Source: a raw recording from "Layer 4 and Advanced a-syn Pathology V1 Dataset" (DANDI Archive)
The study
Alpha-synuclein preformed fibrils, which seed Lewy-like aggregates, were injected into mouse primary visual cortex (V1). Neuronal calcium was then imaged in vivo, in layer 4 at 3-6 months after injection and, in another mouse line, at an advanced stage of pathology.

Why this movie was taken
It is one of many raw recordings collected to follow neuronal activity after injection, and was not chosen for what it shows. Live Scnn1a-Cre:GCaMP8s mouse 1151, V1, 4 months after injection; the file does not say whether it received fibrils or was a control. Two-photon imaging of GCaMP8s, a calcium indicator mainly in layer 4 excitatory neurons; it brightens when they fire and does not label aggregates. The run is labelled DG, read as drifting gratings; stimulus times are not stored. Left: fluorescence, fixed contrast. Right: same field, dF/F above each pixel's 30th percentile in this clip, black 0% to white +118%; fine speckle is noise, embossed edges are tissue motion. A 59.6 s excerpt of a longer run: 150 frames, 0.4 s apart, each averaging four raw frames (10 Hz), so faster events are blurred. Frames were rigidly aligned, smoothed and downsized. Spatial scale not recorded; orientation may be rotated or mirrored.

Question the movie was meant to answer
Which cells in this field change in calcium signal during the visual stimulation run, when, and are any changes shared between cells?

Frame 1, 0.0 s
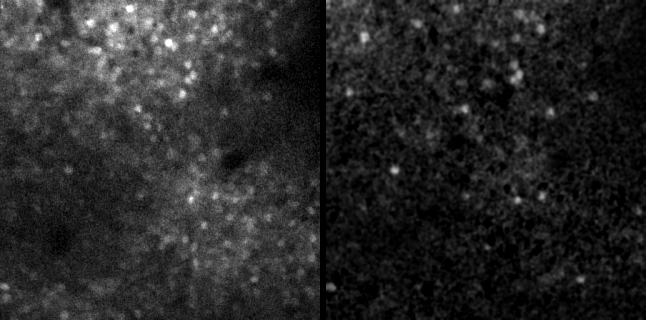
The tissue is layer 4 of mouse primary visual cortex, where excitatory neurons receive input from the visual thalamus and pass it on, mainly to layer 2/3. When these cells fire, calcium enters through voltage-gated channels and binds GCaMP8s, so each soma brightens quickly and then dims as calcium is cleared. In mouse V1, many such neurons prefer one grating orientation or direction, so a drifting grating should recruit a scattered subset of cells, and a different subset when the grating changes. The run tests which neurons respond and whether they do so together. Fibril-seeded aggregates could alter this, but they are unlabelled and this animal's treatment is unknown.

Labelled somata crowd into two patches separated by dimmer tissue, probably from uneven expression, depth or overlying vessels; the darkest gaps are likely vessels. Resting brightness alone does not report firing. At this moment activity is sparse: roughly fifteen to twenty compact, soma-sized spots stand above their own low level in dF/F, including an isolated neuron in the dim region and a small group at the edge of the denser patch, while most cells sit near baseline. These neurons probably fired just before or during this frame, but one frame cannot tell whether a grating drove them or whether they rose together.

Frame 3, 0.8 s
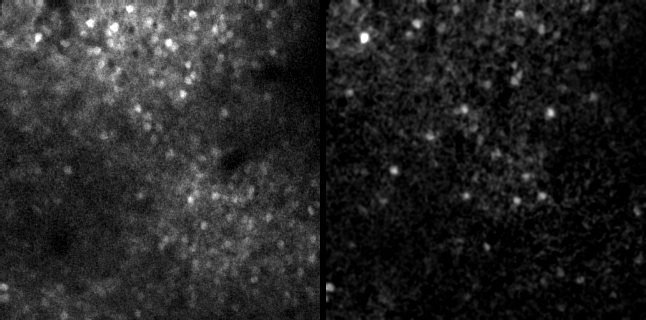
Individual layer 4 neurons are now moving in different directions, over a diffuse field-wide signal that crests at 0.4 s and begins to fall by 0.8 s. One soma in the denser patch climbs within 0.4 s to near the top of the dF/F scale and stays there, so it is probably firing a burst that adds calcium faster than the cell clears it. A second neuron, in the dim tissue beside that patch, rises more gradually, and a few others emerge from baseline, including one between the patches. Meanwhile the small cluster at the patch edge dims, as expected when firing slows and calcium is pumped out.

The isolated neuron in the dim region holds its signal. In other work, GCaMP8s signals from single spikes fall by half in a few hundred milliseconds, so this cell probably keeps spiking rather than showing the tail of one event.

The somatic rises are scattered and most cells stay quiet, so only some cells stand out from the shared diffuse signal. Differently tuned cells responding to a grating could produce this, but so could spontaneous firing.

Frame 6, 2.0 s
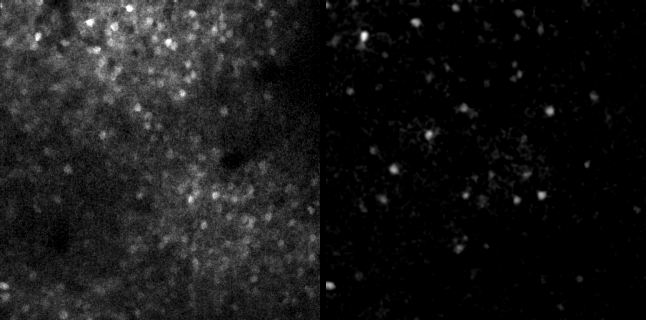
The diffuse signal between somata drains away over this interval while a small set of layer 4 neurons keeps its calcium high. Resting fluorescence falls field-wide, by roughly 15-25 percentage points from its crest. In dF/F the haze vanishes first from the far part of the second patch, by 1.2 s, lingers in the denser patch and along the second patch's near side, and is nearly gone by 2.0 s. It probably comes from labelled dendrites, axons and out-of-focus cells, so its loss suggests shared activity is subsiding. A slight focus shift could also dim it, but would not readily explain cells rising meanwhile.

One neuron between the patches climbs gradually from 1.2 s, and one in the second patch strengthens to 1.2-1.6 s and then eases. The strongest soma starts to decline from 1.2 s but stays bright, and fainter signal appears beside it, probably a neighbouring cell. The isolated neuron still holds, supporting continued spiking. These staggered, sustained signals fit selectively driven cells in a quieting network, but without stimulus times, spontaneous firing remains possible.

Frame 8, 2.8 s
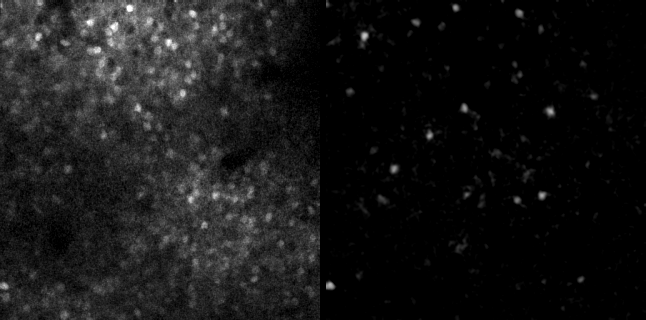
Layer 4 activity keeps thinning, with no shared new response. The strongest soma in the denser patch steps down across both frames, and the weaker signal beside it fades too. Its calcium is probably now being cleared faster than spikes add it, though the slow decline suggests that some firing continues. One neuron at the top of the second patch also dims.

Other cells do not follow. The isolated neuron and the one in the dim tissue beside the denser patch stay high, while a soma at the far edge of the denser patch brightens by 2.8 s. These differing time courses argue for cell-specific drive, whether from tuned visual input or spontaneous firing.

The remaining haze in the second patch breaks up, leaving the diffuse signal at its lowest so far across the whole field. The nearby dark gap, probably a vessel, keeps its outline, so a focus shift is a poor explanation here and a fall in shared activity fits better.

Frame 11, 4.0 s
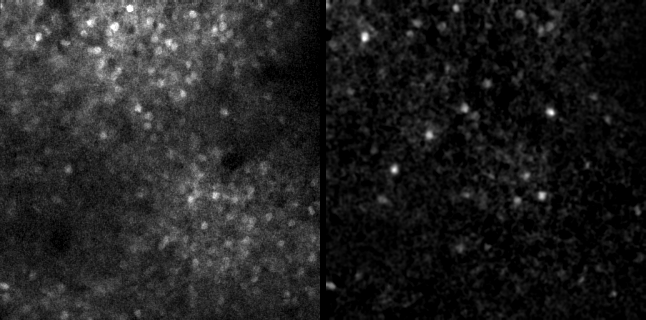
The diffuse signal that had drained away now returns across the labelled tissue. It is barely changed at 3.2 s, appears in both patches by 3.6 s and spreads between them by 4.0 s. This probably reflects renewed shared activity in dendrites, axons and out-of-focus cells. The dark vessel-like gap holds its outline, which speaks against a focus shift as the cause. Because the haze adds to every soma, small joint rises are not proof of synchronous firing.

Against that background, the isolated neuron, the neuron beside the denser patch and the strongest soma brighten by more than their surroundings, suggesting extra spikes on top of sustained firing. Two weaker cells emerge at 3.6 s and persist, one at the margin of the denser patch and one in the second patch. Meanwhile the soma at the denser patch's far edge, which rose by 2.8 s, fades. The network may be re-engaging about 4 s after the first diffuse crest, but recruitment remains selective; whether a grating began here is unknown.

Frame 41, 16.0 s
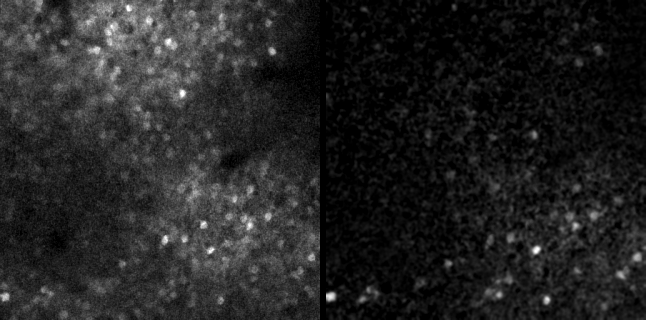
Layer 4 has passed its activity through several groups of cells and now shows a different set above baseline, mostly in the second patch and the tissue around it. The early cells do not stop together: the strongest soma nears baseline by about 9 s, while the isolated neuron stays active to about 8 s and sinks by 14 s. A small group at the denser patch's margin flashes near 6.8 s. One second-patch soma jumps to the top of the scale in 0.4 s at 7.6 s, probably a burst, then declines over seconds. The diffuse signal reaches its lowest level near 10 s and is back by 12 s.

Three second-patch somata are high at 12.0 s and weaker by 14.0 s. A neighbour rises from 14.4 s to near the top by 15.2 s and stays there, while a cell at the opposite field edge, already high at 6.4-8 s, brightens again by 13.6 s and holds. These staggered changes suggest cell-specific firing.

Quiet tissue structure and the vessel-like gap shift modestly between about 4 and 8 s, so depth probably changed. The strongest soma stays visible as a dim cell in place, so its calcium did fall; the isolated neuron's loss is less certain, because its surroundings altered.

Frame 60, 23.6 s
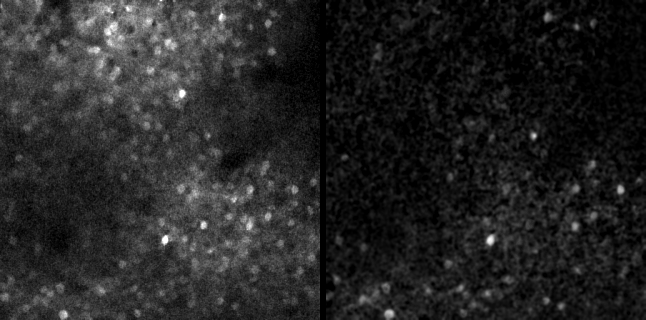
Layer 4 activity has passed to another set of neurons, and a repeating shared rise and fall now runs alongside cell-specific firing. The cell that dominated the second patch at 16.0 s is weaker by 19.6 s and near baseline by 23.6 s, as expected when spiking slows and calcium is cleared. A soma at that patch's margin is high at 19.6 s, falls back, then rises again by 23.2 s and strengthens. A cell on the patch's opposite side fades by 20.8 s and returns from 22.0 s. Two other second-patch somata peak together at 20.4 s, then dim together, the clearest joint response so far.

The diffuse signal follows the same course, cresting near 16.0 and 20.0 s, nearly vanishing at 21.6 s and climbing again by 23.6 s. Crests about 4 s apart point to a repeating input, for which a visual stimulus cycle is a good candidate, though arousal could also fluctuate. Quiet tissue structure holds, so a depth shift is unlikely. One neuron between the patches stays up throughout, so the shared fluctuation does not dictate every cell's firing.

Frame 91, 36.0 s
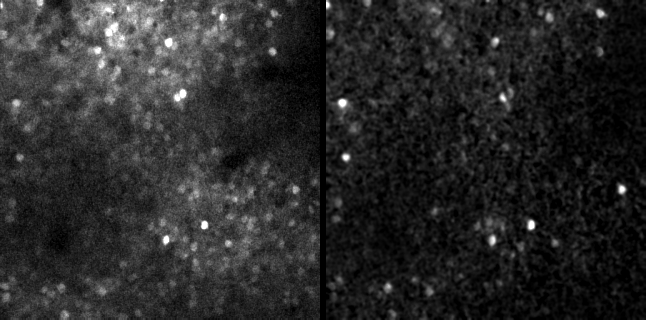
Layer 4 activity comes to rest on a few strongly active, widely spaced neurons after a shared burst. Near 26.8 s several somata rise within about 0.8 s, including one in the second patch that climbs from near baseline, one beside the dim tissue, and the cell between the patches. The second-patch soma keeps going: it is near the top of the dF/F scale for most of 32.0-36.0 s, dipping near 33 s just after the diffuse signal falls, so repeated spiking probably replaces the calcium it clears.

Two neurons at the field edge beyond the dim tissue differ in timing. One is already high by 32.4 s and holds, while the other is weaker at 32.0 s, climbs from 34.0 s and stays high. A denser-patch soma emerges from 34.0 s and strengthens, as two faint cells between the patches fade. Across the second patch, the far-edge cell nears the top of the scale by 35.2 s.

The diffuse signal crests again near 36.0 s, now strongest in the denser patch. Tissue structure is little changed, so staggered recruitment on top of a shared input fits better than a depth shift. At the denser patch's margin, two touching somata are now distinct, so light from one may contaminate the other's signal.

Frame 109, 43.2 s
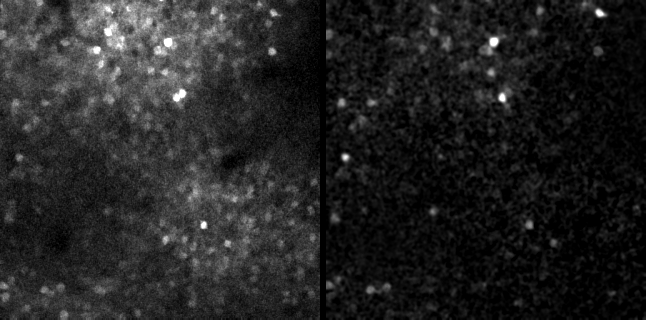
Layer 4 activity shifts from the second patch toward the denser patch, after a shared pause. Near 37.6 s at least five strongly active neurons dip together, including the second patch's strongest soma, the growing denser-patch soma and an edge neuron, and recover by about 38.4 s. The diffuse signal falls and returns with them, so they probably share an interrupted input.

The handover falls at 41.2-42.0 s. The second patch's far-edge cell, already weakening by 39.2 s, and the soma at that patch's margin drop to near baseline by 41.6 s; its strongest soma, high through 40.8 s, also falls. In the denser patch, the soma that emerged at 34.0 s nears the top of the scale by 42.4 s, another appears between it and the touching pair from 41.6 s, and one cell of that pair strengthens.

The diffuse signal is minimal at 41.2-41.6 s and returns at 42.0 s mainly around the denser patch, suggesting a local shared rise there. Quiet tissue structure does not change across the switch, so tilt is unlikely; a new stimulus or recurrent excitation could produce it. Of the two field-edge neurons, one dims from about 40.8 s while the other stays active. Without stimulus times, a grating change cannot be confirmed.

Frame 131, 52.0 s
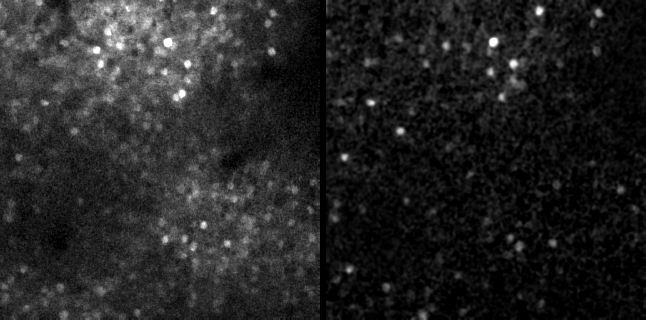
Layer 4 activity stays concentrated in and around the denser patch, where neurons take the lead in sequence while partly sharing rises. The soma between that patch's strongest cell and the touching pair climbs to a peak around 49.6-50.4 s, then weakens by 51.6 s. A close neighbour is faint at 49.6 s, rises through 50.4 s, is bright by 51.2 s and stays up, while the active member of the pair declines. Farther into the patch, another cell is high at 48.4-48.8 s, weaker by 50.4 s and much reduced by 51.6 s. In the dimmer tissue beyond, one neuron brightens by 48.8 s and a second emerges from 50.4 s.

Two second-patch somata also switch on together at 48.8 s, within one 0.4 s frame, as the formerly strongest soma there sinks toward baseline. The diffuse signal crests at 48.8 and 50.4 s, when several of these cells peak, so a shared drive probably modulates them while tuning or local inhibition decides which cell leads.

The patch's strongest soma stays near the top of the scale whenever sampled, so it probably keeps firing, although saturation of the display hides changes.

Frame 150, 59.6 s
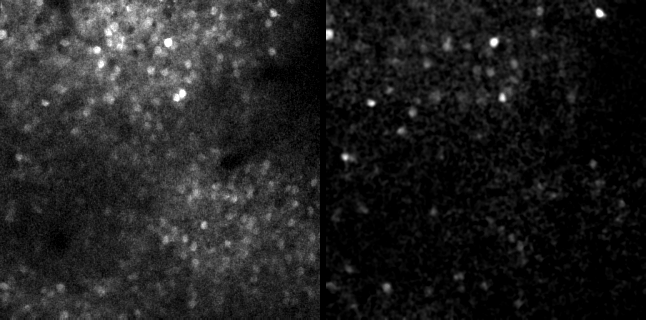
Layer 4 goes through two field-wide dips and recoveries, about 4 s apart, that many active neurons share. At 52.8-54.0 s the haze vanishes while the touching pair's active cell, the neighbour that rose at 51.2 s, the neurons in the dimmer tissue beyond and an edge cell all fall, most to less than half of their preceding level, then recover. The patch's strongest soma dips too. At 56.8-57.6 s the haze nearly vanishes again and returns from 58.4 s, most clearly around the denser patch; one neuron beyond that patch weakens with it and is strong again by 59.2 s, and the pair's active cell also dips and recovers. A pause in shared drive, such as a gap between stimuli or an arousal change, could do this. The vessel-like gap keeps its outline, so a focus shift is a poor explanation.

Other changes are cell-specific. In the second dip the strongest soma stays high, while the neighbour that rose at 51.2 s declines from about 56.4 s and does not recover as the haze returns, probably as its spiking slows. A neuron at the field edge is bright by 59.2 s, and the two recently active second-patch cells are now near baseline. Shared fluctuation thus modulates many neurons on top of selective firing.

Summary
Layer 4 excitatory neurons relay thalamic visual input. Their spiking admits calcium, and GCaMP8s dims as that calcium is cleared. This network used small, changing subsets of neurons while most stayed near baseline, on top of a diffuse field-wide signal that rose and fell about every 4 s, by roughly 9% from trough to crest. From 0 to 4 s scattered cells were active. A second-patch soma burst at 7.6 s, and by 16 s that patch dominated. Its leading members changed by 23.6 s; several cells rose together near 26.8 s, and one of its somata stayed high to 40.8 s. At 41.2-42 s activity passed to the denser patch. The kymograph shows one soma there, different from the early strongest cell, with a weak transient near 6.5-8.5 s, a rise from about 34 s, and a strong signal from about 41 s to the end. Its neighbour strengthened near 42 s, peaked around 50 s and fell near 52 s. A depth shift at about 4-8 s probably contributed to some early changes; tissue structure was nearly stable afterwards.

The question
The movie answers partly. Which cells change and when is clear: compare 0.0-2.8 s (scattered cells), 16.0 s (second patch) and 43.2-59.6 s (mainly the denser patch and nearby dim tissue). Slow envelopes are mostly cell-specific, with staggered onsets and opposing directions. A faster component is shared: the diffuse signal has a 4.0 s period, and strongly active somata dip at the same phase, as at 37.6 and 53.6 s. Tissue structure is the same at troughs and crests, which argues against focus shift. Four other recordings of the dataset, from this and other mice, show the same period, cresting within about 0.8 s of the same point counted from recording start; one other does not. This is probably the stimulus cycle, since grating responses in neuropil are more reliable than in somata in layer 2/3 (PMC5519560). Somata still receive some neuropil light. Without stimulus times, no change can be assigned to a particular grating, nor can any be attributed to fibrils.

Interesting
First, one denser-patch soma stays elevated for about 18 s after an 8 s climb. It was visible at rest at 0.0 and 16.0 s, so it did not simply come into focus. It dips by about a third in just over a second near 53.6 s and recovers, so very poor calcium clearance is unlikely; repeated drive, arousal or altered excitability fit better. I am fairly sure the elevation is real, unsure of its cause. Targeted electrophysiology with stimulus logs would test this.

Second, activity switches from the second patch to the denser patch within about 0.8 s at 41-42 s, without a change in quiet tissue structure. A new stimulus, regional visual drive or network state could do this. My confidence is good for the switch, low for the mechanism. Retinotopic mapping, pupil tracking and stimulus logs would separate these.

Third, one cell of the touching pair is bright at rest throughout and rises modestly, briefly near 6-8 s and by about 40% from 26 s, while its neighbour more than doubles. It may express more indicator, fire steadily or be unhealthy, and its neighbour's light may contribute. I am moderately sure of the contrast. A static co-expressed marker, longer recording and later histology for nuclear indicator and phosphorylated alpha-synuclein would help.

